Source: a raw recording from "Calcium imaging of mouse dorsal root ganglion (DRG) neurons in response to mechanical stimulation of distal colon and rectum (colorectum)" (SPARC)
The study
Dorsal root ganglia (DRGs) from T12 to S1 are imaged ex vivo, still connected to the colorectum, while it is distended, sheared by fluid flow or perfused with chemicals. The aim is to characterise the chemosensitivity of colorectal afferents and locate them among the DRGs.

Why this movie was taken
It is one of many recordings made to survey responses ganglion by ganglion. It shows the S1 DRG of mouse 20200123 (female, 16.7 weeks, saline group). According to the file name, the stimulus is mucosal shear (20-30 ml/min in the record); 'lyr1' may be a focal layer, which is not confirmed. VGLUT2 sensory neurons express GCaMP6f, which brightens when calcium rises; only a small share of a ganglion's neurons serve the colon. Top: widefield fluorescence, reduced in size. Bottom: the same field aligned, showing each spot's rise over baseline relative to its surroundings (black none, white 4%), lightly smoothed. It hides field-wide changes; movement, focus shifts, debris or dust can light it up. 175 frames, 0 to 34.8 s, one in 12 kept, so brief events can be missed. Stimulus onset and scale are not recorded; the record's frame rate and pixel size do not fit this file.

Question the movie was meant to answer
Do any neurons in this ganglion change calcium during the recording, and if so where and when?

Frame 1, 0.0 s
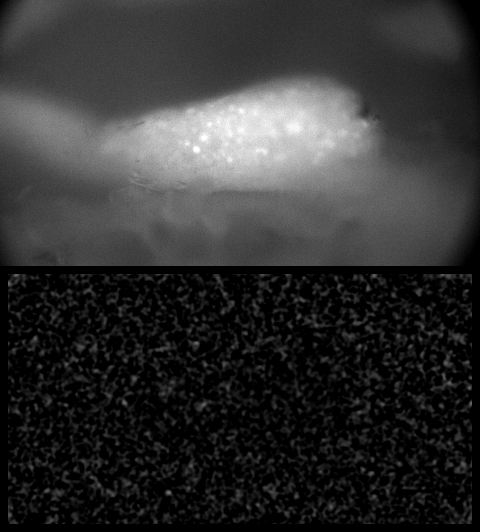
The S1 dorsal root ganglion holds the cell bodies of sensory neurons, each with one axon branch running to the periphery and another to the spinal cord. In the mouse, S1 and its lumbosacral neighbours supply the distal colorectum largely through the pelvic nerve, but S1 held only about 8% of the colorectal neurons found in one survey (PMC6513768). When flow shears the mucosa, sensitive endings should depolarise and fire. Spikes that invade the soma open voltage-gated calcium channels, and the calcium that enters brightens GCaMP6f within a fraction of a second; the signal then fades as calcium is cleared, fast enough to separate single spikes up to about 4 Hz in such ganglia (PMC6513768). The soma thus reports events in a distant gut ending, and only a few of these VGLUT2 neurons probably serve the colon, so sparse responses are expected.

Here the ganglion is a swollen spindle tapering into a nerve or root, which cannot be identified from this view. Dozens of round somata stand out over a diffuse glow, probably from deeper neurons and axons. The brightest need not be active: indicator level, resting calcium and focal depth also set their brightness. No soma shows a convincing rise over baseline, because the weak speckle is just as strong outside the ganglion as within it. The visible neurons therefore appear quiet, though whether shear has begun is unknown.

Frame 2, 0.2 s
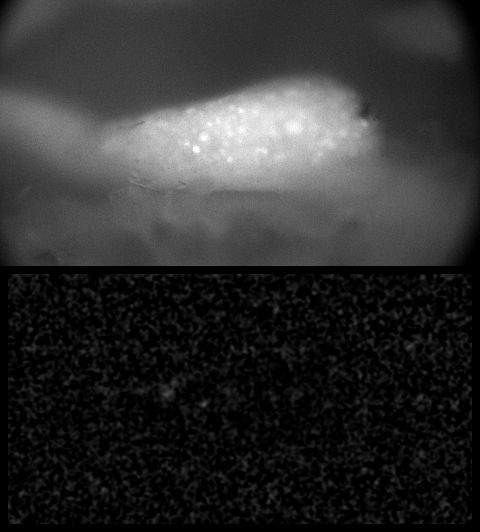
The S1 neurons still give no clear sign of firing. The somata keep the same relative brightness over these 0.2 s; the speckle has roughly halved over the whole field, which comes from the smoothing in time, not from the tissue.

One place deserves following. In the half of the ganglion that tapers toward the nerve or root, a faint, diffuse patch now stands at about 1%, twice the speckle, close to the ganglion's margin. If real, it could be a small calcium rise in a neuron below the surface, whose light is scattered by the tissue above it, or in a few neighbouring cells. A slight focus shift or tissue movement could produce the same thing. GCaMP6f signals from a spike burst should outlast several of these frames, so persistence at a fixed site would favour activity. A smaller spot sits on one of the very brightest somata, where small drifts in a strong resting signal are easily mistaken for calcium, so I give it little weight. Nothing ties either to shear.

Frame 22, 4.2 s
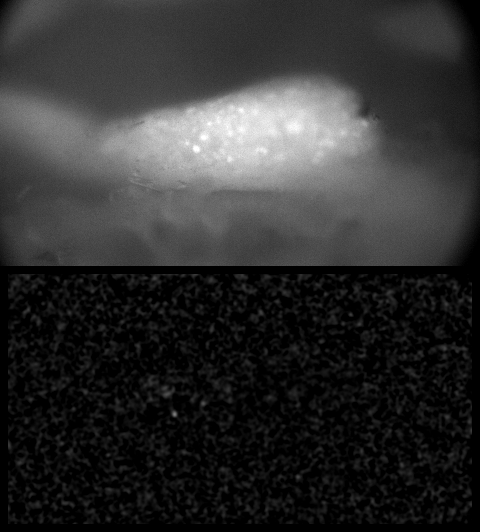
A few S1 neurons are becoming active one at a time, each at its own site. On the side of the bright cluster away from the taper, one compact, soma-sized site rises from about 0.6 s, is clear by 1.6 s, dips at 2.0-2.2 s, peaks at about 2.5% around 2.8-3.6 s and is gone by 4.2 s. On the tapered side of the cluster, a second site flickers at 2.2-2.4 s and now stands out alone at about 1.5%. Neither coincides with a conspicuously bright soma, so these would be cells with low resting fluorescence.

Waxing and waning fit short spike bursts, with calcium cleared between them. The earlier patch persists at its place near the margin, between about 0.8 and 1.8%, which strengthens it as a candidate deeper neuron.

Just after 3.8 s the whole ganglion also begins a jolt, so far less than a tenth of a soma's width. The first cell was already fading and the second had flickered earlier, so movement does not explain them. The jolt could be the first mechanical trace of flow starting, but that is a guess. Activity before it is more probably spontaneous, if so.

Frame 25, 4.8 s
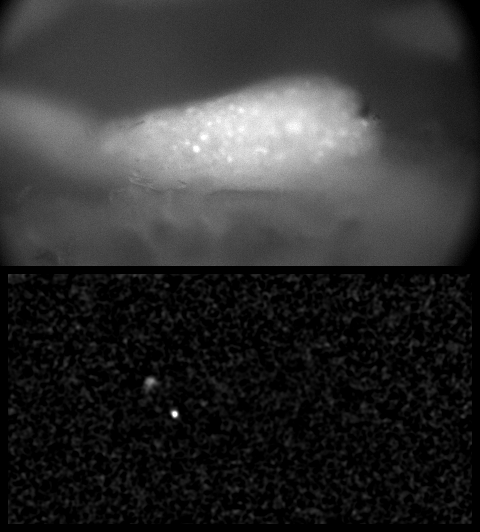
One S1 neuron is now responding strongly, and it gives the best evidence of firing so far. The compact site on the tapered side of the bright cluster climbs in every frame from 4.2 s and reaches the 4% ceiling by 4.8 s; in the unclipped fluorescence its rise is about 7%. It stays soma-sized and fixed. A single spike should bring GCaMP6f to its peak within about 0.1-0.2 s, so a rise lasting at least 0.6 s suggests a train of spikes whose calcium entry outpaces clearance. Most other somata stay quiet, as selective activation would predict.

A second neuron, probably deeper because its patch is broader, brightens with it at the ganglion's margin, to about 2% by 4.8 s. It is not the earlier patch, which lies farther in and fades meanwhile. Movement is a poor explanation: once the jolt is corrected, the rest of the margin stays almost unchanged.

Both rises follow the jolt, which is largest at 4.6 s. In another shear recording of this ganglion the same two sites rise together just after a jolt, the marginal one weakly, and in a distension recording both rise with the steps. They are therefore probably mechanosensitive colorectal afferents answering the start of the stimulus, though no flow trace confirms it.

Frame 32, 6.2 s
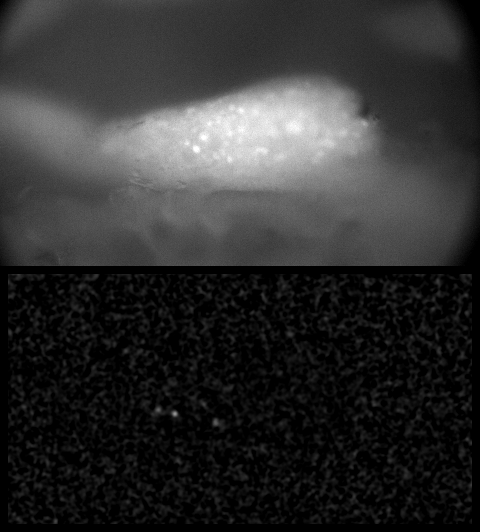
The strongly responding S1 neuron has probably slowed or stopped firing and is clearing its calcium. It stays at or near the 4% ceiling for about a second, so its peak is hidden, then falls from 5.8 s to about half that ceiling by 6.2 s, without moving. Its unclipped signal halves in about 0.3-0.4 s. A sustained rise followed by such a decay fits a spike train that ends while pumps and exchangers remove calcium faster than it enters.

As it fades, two weaker compact sites emerge. One, a little farther toward the taper, is faint from about 5.6 s and reaches about 1% by 6.2 s; it is probably a separate neuron beginning to fire. The other, from about 6.0 s, lies across the bright cluster at the site active in the first 4 s, so that neuron is resuming after about 2 s of quiet. Their different timing again argues against a shared focus shift.

The deeper neuron at the margin is back near baseline by 5.8 s. The patch farther in flickers at 5.2-5.4 s at its old site. Each stays in its own place, so these look like two cells and not one drifting particle. The brief marginal response suggests a cell that fires mainly at stimulus onset, if the jolt marks it.

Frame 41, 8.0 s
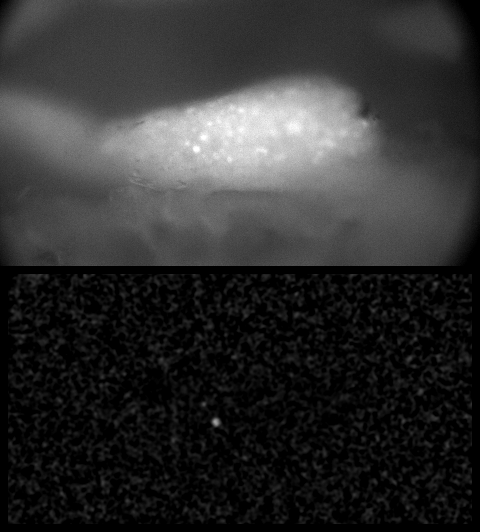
Activity has shifted between S1 neurons. The neuron across the bright cluster is now the main responder: its compact site stays fixed for about 2 s and strengthens to a little over half the 4% ceiling by 8.0 s. That persistence supports repeated firing that keeps calcium entry ahead of clearance. A fainter spot close by lies on one of the brightest somata and has held near 1% since the start, so I read it as slow drift of a strong resting signal and not as a response.

The earlier strong responder drops near the speckle by 6.8 s, returns at about 1.5% at 7.4-7.6 s and is lost again by 8.0 s, as a short second burst would do. Its weaker neighbour toward the taper fades from about 1% over 6.4-7.0 s. The ganglion barely moves during these seconds, so movement is an unlikely cause, and clearance after a few spikes fits better. A faint rise at 7.2-7.6 s beside that neighbour, slightly nearer the taper, is close to the speckle and needs to persist.

Staggered activity in so few cells fits selective recruitment. The across-cluster cell was active before the jolt, which favours ongoing discharge for that one.

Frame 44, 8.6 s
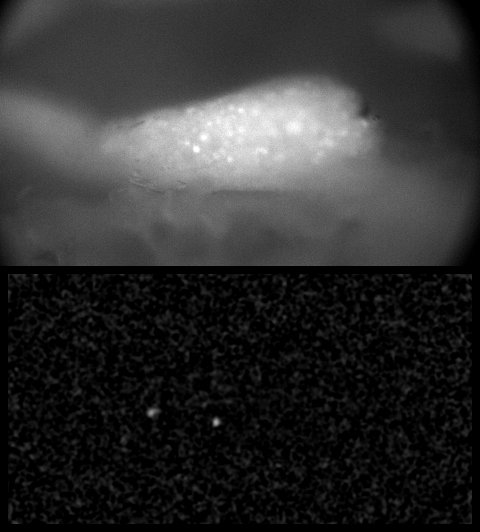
Another S1 neuron is starting to fire while the responder across the bright cluster remains active. Its site lies nearer the taper than the earlier strong responder, so it is a different cell. It is weak at 8.2 s, then strengthens at 8.4 and 8.6 s to half the 4% ceiling. This climb over about 0.4 s suggests several spikes adding calcium faster than it is cleared.

The site is a compact core with a dimmer extension away from the tapered end. The extension coincides with the weak neighbour seen at about 6 s, and both sites can be made out side by side at 8.2-8.4 s, so two adjoining neurons are the best reading. They may share a patch of gut wall or simply be neighbours.

The established responder holds a steady, fixed signal at about 2.4%, which argues against a shared focus shift and fits continued firing. The earlier strong responder is silent. The new cell begins more than 4 s after the jolt; if the jolt marks the onset of flow, this neuron is recruited late, or it fires spontaneously.

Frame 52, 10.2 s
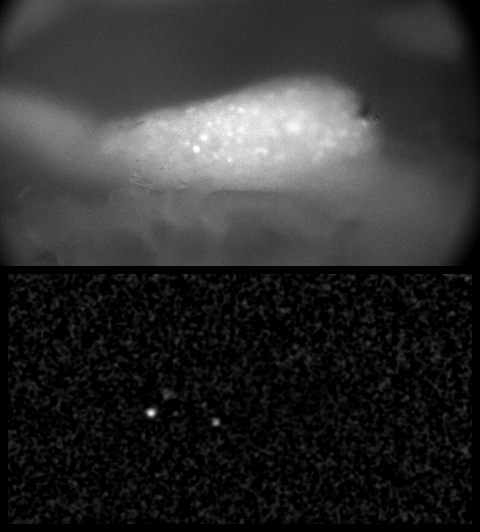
The newest S1 neuron, nearest the taper, has become the dominant responder, probably through a sustained spike train. Its signal climbs from about half the 4% ceiling to near it by 9.0-9.2 s, and stays close to it until 10.2 s, so its calcium entry must roughly keep pace with or exceed clearance. The dim extension shrinks while the core strengthens. Light scattered from the core should have grown with it, so the adjoining cell was probably active briefly on its own.

The responder across the cluster reaches about 3% at 9.2-9.4 s, falls sharply to 1.2% by 10.0 s, then partly recovers at 10.2 s, as if its firing paused and resumed. Between the two, the early strong responder returns: it is visible from about 9.0 s, peaks at 2% at 9.8 s and is nearly gone by 10.2 s, another short burst from the same cell. Such independent time courses argue against a shared focus shift.

The patch of the first seconds, inside the margin, reappears at its old site by 10.0 s, which favours a deeper neuron. The cells thus differ in pattern even if they share one stimulus.

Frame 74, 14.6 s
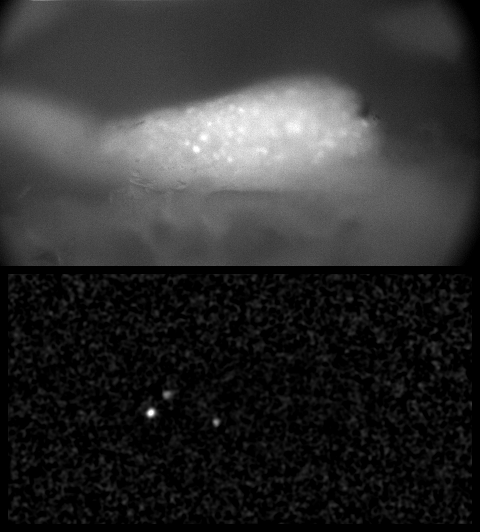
The dominant S1 neuron, nearest the taper, is now in a prolonged high-calcium state. Its compact, fixed signal stays at or near the 4% ceiling from 10.2 to 14.6 s, with shallow dips at about 12.0-13.0 s, well beyond GCaMP6f's decay after one burst, so spikes probably keep arriving. Sustained firing would suit a slowly adapting ending under steady stimulation, but also ongoing spontaneous discharge.

The neuron across the cluster behaves differently: it is lost at 10.8-11.0 s, returns weakly from 11.2 s, then holds a moderate signal from 12.4 s, as if firing stopped and restarted. The early strong responder, lying between them, flares once more to 1.7% at 11.0 s and is gone by 11.8 s. It therefore answers in repeated short bursts that shrink after its first large response.

The patch inside the margin waxes and wanes at one place, near 2% at 11.4 s and again at 14.6 s, and is compact at the end. It is the site active in the first 4 s, so a deeper neuron that fires on and off is now likely. The half of the ganglion away from the taper shows no response.

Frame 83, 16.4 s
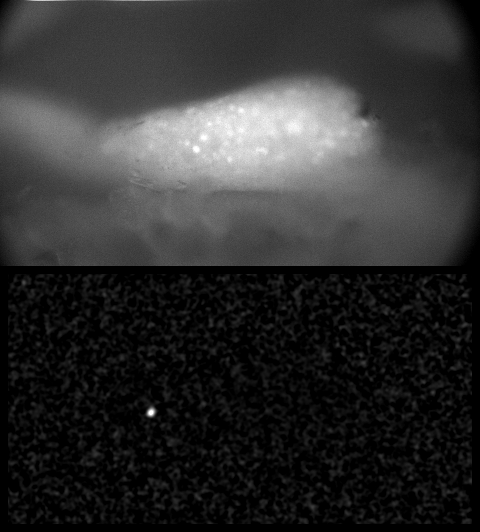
The active group of S1 neurons has shrunk to one cell. The dominant neuron holds its calcium at or near the 4% ceiling throughout, fixed and soma-sized, so the high state has now lasted about 7 s. In the unclipped fluorescence the rise averages about 5% with no slow decline, so entry and clearance stay balanced. Repeated spiking that keeps replacing cleared calcium remains the best explanation, and the shallow dips seen earlier make settled debris unlikely.

The neuron across the cluster weakens by 14.8 s and is lost by 15.2 s, while the deeper neuron inside the margin fades more gradually and disappears by 15.6 s. Both probably stopped firing or slowed until clearance outpaced entry. Their nearby but separate losses beside an unchanged neighbour argue against a whole-field focus shift.

If all three share a steady stimulus, the two weaker cells could be adapting faster; but both were active before the jolt at about 4 s, so intermittent spontaneous firing is at least as likely for them. No other neuron replaces them by 16.4 s.

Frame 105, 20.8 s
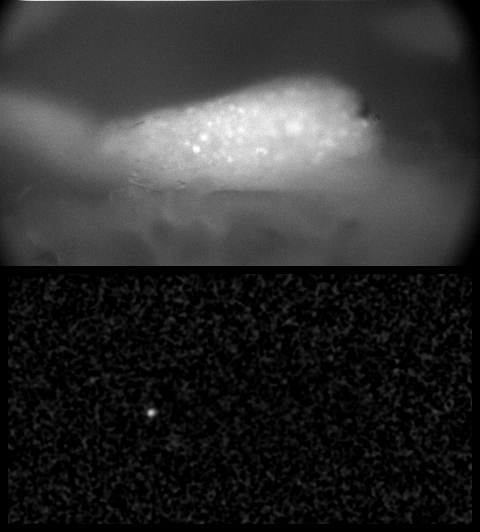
The dominant S1 neuron has probably lowered its firing rate without stopping. Its soma dips to about three-quarters of the 4% ceiling at 16.8-17.0 s, regains it until about 19.0 s, then falls to just under 60% of it by 19.6-19.8 s and climbs back to about 80% at 20.6 s. If spiking had ended, clearance should have kept driving calcium down, so a wavering lower level suggests a slower and less regular train. Adaptation to a steady stimulus, a weaker stimulus or drifting spontaneous discharge could each do this.

Weaker cells again take brief turns. The early strong responder, between this neuron and the cluster, fires two bursts, at about 18.0 and 18.8-19.0 s, reaching about 2.4 and 1.9%. The neuron across the cluster returns at about 1% from 19.0 to 20.6 s, waxing and waning. A very faint diffuse area appears from about 19.8 s toward the opposite edge from the earlier marginal patches, too close to the speckle to count. The half away from the taper stays silent, and the ganglion shifts too little to explain these changes. Nothing ties the slowing to shear.

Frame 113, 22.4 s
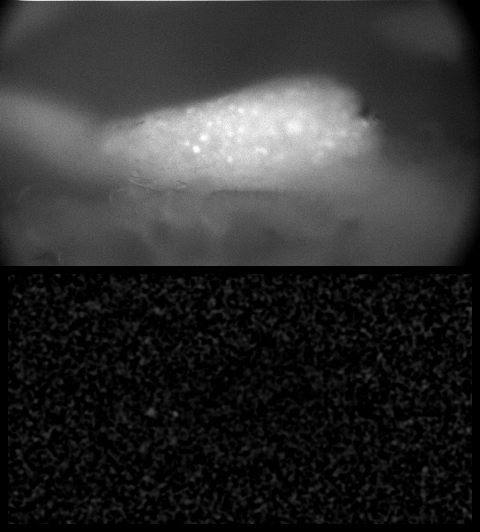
The dominant S1 neuron has probably stopped its long spike train, or nearly so, and is clearing its calcium. Its soma falls without moving from its lower level, already declining at 20.8-21.0 s, almost to speckle by 21.8-22.0 s, ending a high-calcium state of roughly 12 s. A smooth fall over about a second fits extrusion and buffering as entry drops, and makes settled debris unlikely. It is slower than the early responder's first decay, so a few spikes may still have arrived during it. A weak, broader signal returns there at 22.4 s, perhaps a few new spikes, but it needs to persist.

The early responder, between this neuron and the cluster, behaves differently: it appears at 21.2-21.4 s, is clearest at 22.0-22.2 s while the dominant cell is lost, and lingers at 22.4 s. That fits another short burst and argues against a shared loss of focus. The deeper neuron inside the margin flickers at its usual site at 21.4-21.6 s. A faint diffuse area toward the opposite edge at 21.6-21.8 s remains at the speckle.

Adaptation, the end of shear or a pause in spontaneous firing could each explain the shutdown.

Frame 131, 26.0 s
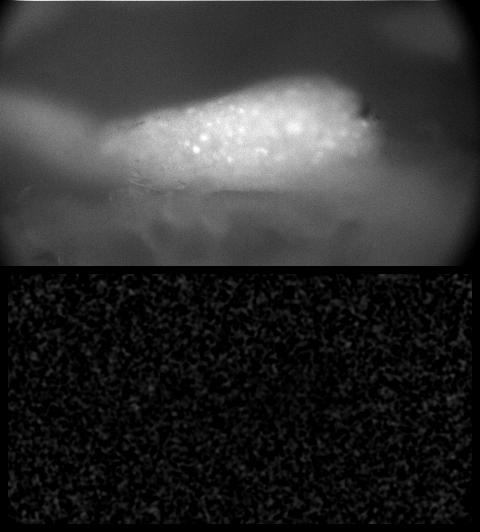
The responding S1 neurons have fallen nearly silent, the longest lull since firing first became convincing. The weak return in the formerly dominant neuron peaks at only about 1.6% at 22.6 s and has sunk to speckle level by 23.8 s. That would fit a few late spikes whose calcium was cleared, with no new sustained train. The early responder, which had been bursting, is quiet by 23.0 s apart from a small rise of about 1%, twice the speckle, at its site at 24.6-24.8 s, probably a brief burst. The deeper neuron inside the margin may do the same at 25.2-25.4 s, at its usual site and also near 1%. A faint spot at 26.0 s lies at a place with no earlier activity and I would not count it.

The other somata keep their usual appearance and sharpness, so loss of focus does not explain the silence. With several cells quiet together, a weakened or ended common stimulus becomes somewhat more plausible, but adaptation or a shared pause in spontaneous firing would look the same.

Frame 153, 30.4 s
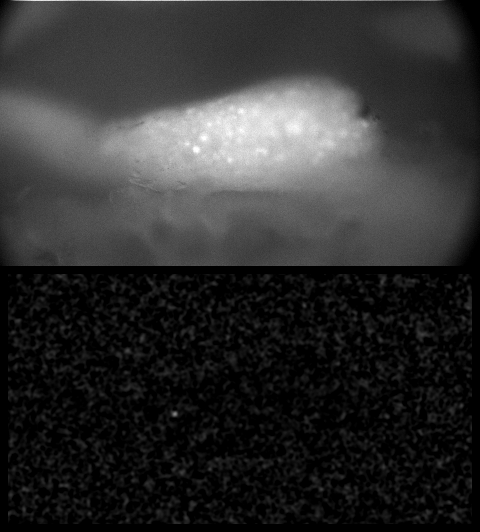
One S1 neuron breaks the lull with two clear bursts and a smaller third, while the other earlier responders stay almost quiet. It is the early responder on the tapered side of the bright cluster. Its site begins to rise at about 26.2 s, peaks at 3.2% at 27.2 s and is at speckle level by 28.2 s; it returns at 29.0 s, peaks again at 3.2% at 29.2-29.4 s, falls to 1% by 30.0 s, then rises slightly to 1.6% at 30.4 s. Short spike trains about 2 s apart, with calcium cleared between them, would explain this. The formerly dominant neuron stays at baseline.

At 26.0-26.2 s the whole ganglion jolts again, about 22 s after the first jolt and in the opposite direction, and then stays displaced. A weak streak along its margin follows from that. The shift is less than a tenth of a soma's width and happens once, whereas the neuron brightens and dims repeatedly, so movement does not make the bursts. A natural guess is that flow stops or changes here and this mechanosensitive cell answers the change, but no flow record confirms it, and this cell had also burst before.

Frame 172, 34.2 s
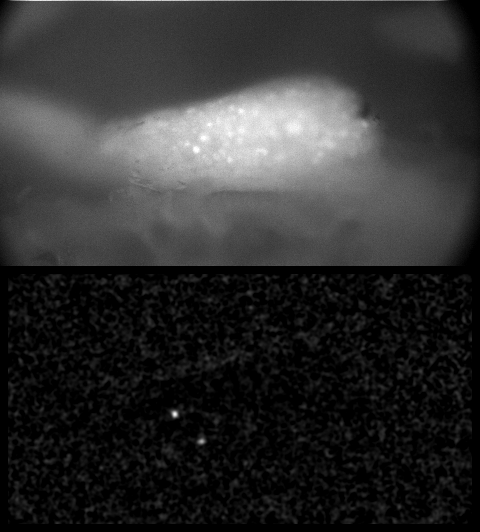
The S1 neurons have come back to stronger activity, with two firing together again. The early responder, on the tapered side of the bright cluster, finishes its last small burst by about 31.2 s, rises again from 32.2 s to 2.7% at 32.6 s, weakens at 33.0 s, then reaches about 3.5% at 33.6 s and wavers near 3% to 34.2 s. The dips probably reflect calcium clearance between spike trains, now too close together for a full return to baseline. The formerly dominant neuron stays at baseline throughout.

A second neuron emerges from 33.4 s and reaches about 2.2% by 34.2 s. It lies just beyond the bright cluster, toward the edge opposite the marginal patches, at a place with no earlier rise, so it is newly active and not the earlier across-cluster cell. That cell shows only a faint signal nearby. The deeper neuron inside the margin flickers at its usual site at 31.6-31.8 and 32.4-32.6 s.

The weak streak along the margin reflects the ganglion's lasting displacement, now almost constant, so it cannot produce these compact rises. The lull was therefore reversible. A delayed response to whatever moved the ganglion at 26 s and spontaneous firing still look alike.

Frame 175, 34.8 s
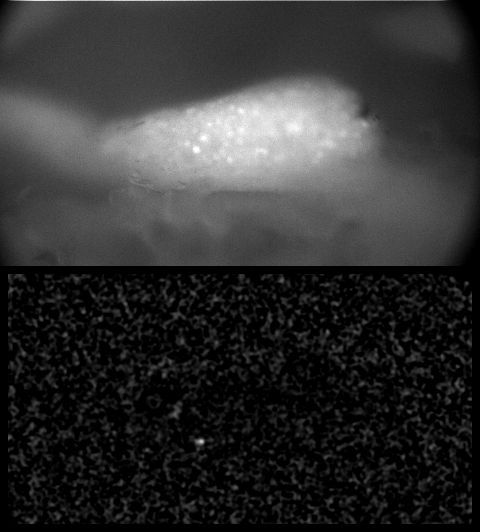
The two co-active S1 neurons part ways as the recording ends. The early responder, on the tapered side of the bright cluster, holds about 3% until 34.4 s, weakens to 2% by 34.6 s and 1.3% at 34.8 s, probably because its spike train stopped and clearance took over. The newly active neuron beyond the cluster keeps a strong, fixed signal throughout, so its firing probably continues. The stronger speckle in the last frame comes from the smoothing running out of frames, and makes the fading cell look ragged. A dim spot at 34.4-34.6 s, at about 1%, sits at the across-cluster neuron's site, perhaps a weak burst.

Over the whole movie, a few neurons around the bright cluster and toward the taper show repeated calcium rises with separate timing, while the half away from the taper shows no convincing response. That fits sparse afferent activity. Two of them rose together just after the ganglion's first jolt, as they do in other recordings of this ganglion, and are probably mechanosensitive colorectal afferents. Two others were active before it and are better explained by ongoing discharge. Without a flow record neither reading is certain.

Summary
The somata of S1 sensory neurons report firing through calcium: spikes open voltage-gated channels, calcium brightens GCaMP6f, and clearance dims it. A neuron across the group of brightest somata is active from about 0.6 to 3.8 s, again from 6 to 15 s with pauses, and weakly later. The early responder, on the tapered side of that group, rises from 4.2 s, reaches the 4% ceiling by 4.8 s, decays by 6.6 s, then returns in short bursts at about 7.5, 9.8, 11, 18-19, 22, 27, 29 and 32-34.8 s. A third, nearest the taper, starts at about 8.2 s and stays high until about 21 s, probably through repeated spiking. Two deeper cells lie near the margin: one peaks once, at about 5 s; the other is active at 0-4 s and 10-15.5 s and flickers later. A weak neighbour of the third cell appears at 5.6-6.8 and 8.2-8.6 s. A late neuron starts at 33.4 s. Activity nearly stops at 23-26 s.

The whole ganglion jolts at about 4.0 s and back at about 26.0 s, each time by less than a tenth of a soma's width. These may mark flow starting and stopping, but no record confirms it.

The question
Yes. Four neurons change calcium clearly, and three weaker ones probably do, all in the half toward the taper, up to and just beyond the brightest somata. The 6.2 s frame shows the early and across-cluster responders and the weak neighbour, 14.6 s the sustained neuron with the across-cluster cell and the inner marginal one, and 22.4 s the sustained cell's weak return beside the early responder. The 34.8 s frame adds the late neuron. Fixed sites with separate timing support activity over a shared focus shift, and correcting the jolts does not remove them.

The movie answers where and when well for the strongest cells. It cannot prove shear sensitivity. However, the early responder and the outer marginal cell rise just after the first jolt, do so together in another shear recording of this ganglion (the marginal one weakly), and rise with the steps of a distension recording. They are probably mechanosensitive colorectal afferents. The across-cluster and inner marginal cells were active before the jolt, so ongoing discharge is likelier for them.

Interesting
1. Neighbouring neurons differ in tempo: one holds high calcium for about 12 s, another repeatedly bursts, a third responds once. They could be slowly and rapidly adapting afferents, or spontaneous patterns. I am confident of the calcium difference, less of its cause. Repeated, timestamped shear with single-fibre recording, and a no-flow control, would test this.

2. Active cells gather in one region while the far half lacks convincing responses, and the main sites in other recordings of this ganglion fall in the same region. This could reflect grouping by target, or focal depth and tissue scatter. In L6, high-threshold muscular afferents cluster caudally while other classes spread out (PMC6513768). Whether S1 does the same is a guess from one ganglion. Retrograde labelling from the colorectum plus volumetric imaging across mice would separate these.

3. The strongest responders do not coincide with the brightest somata. Low resting calcium or low indicator could make small entries give large fractional rises. Bright somata are not simply unresponsive: one of the brightest, silent here, rises strongly late in a distension recording of this ganglion. So stimulus preference is a better explanation for that cell than saturation or poor health. Depolarising the whole ganglion with potassium and measuring each soma's maximum response and GCaMP6f level would test the rest.

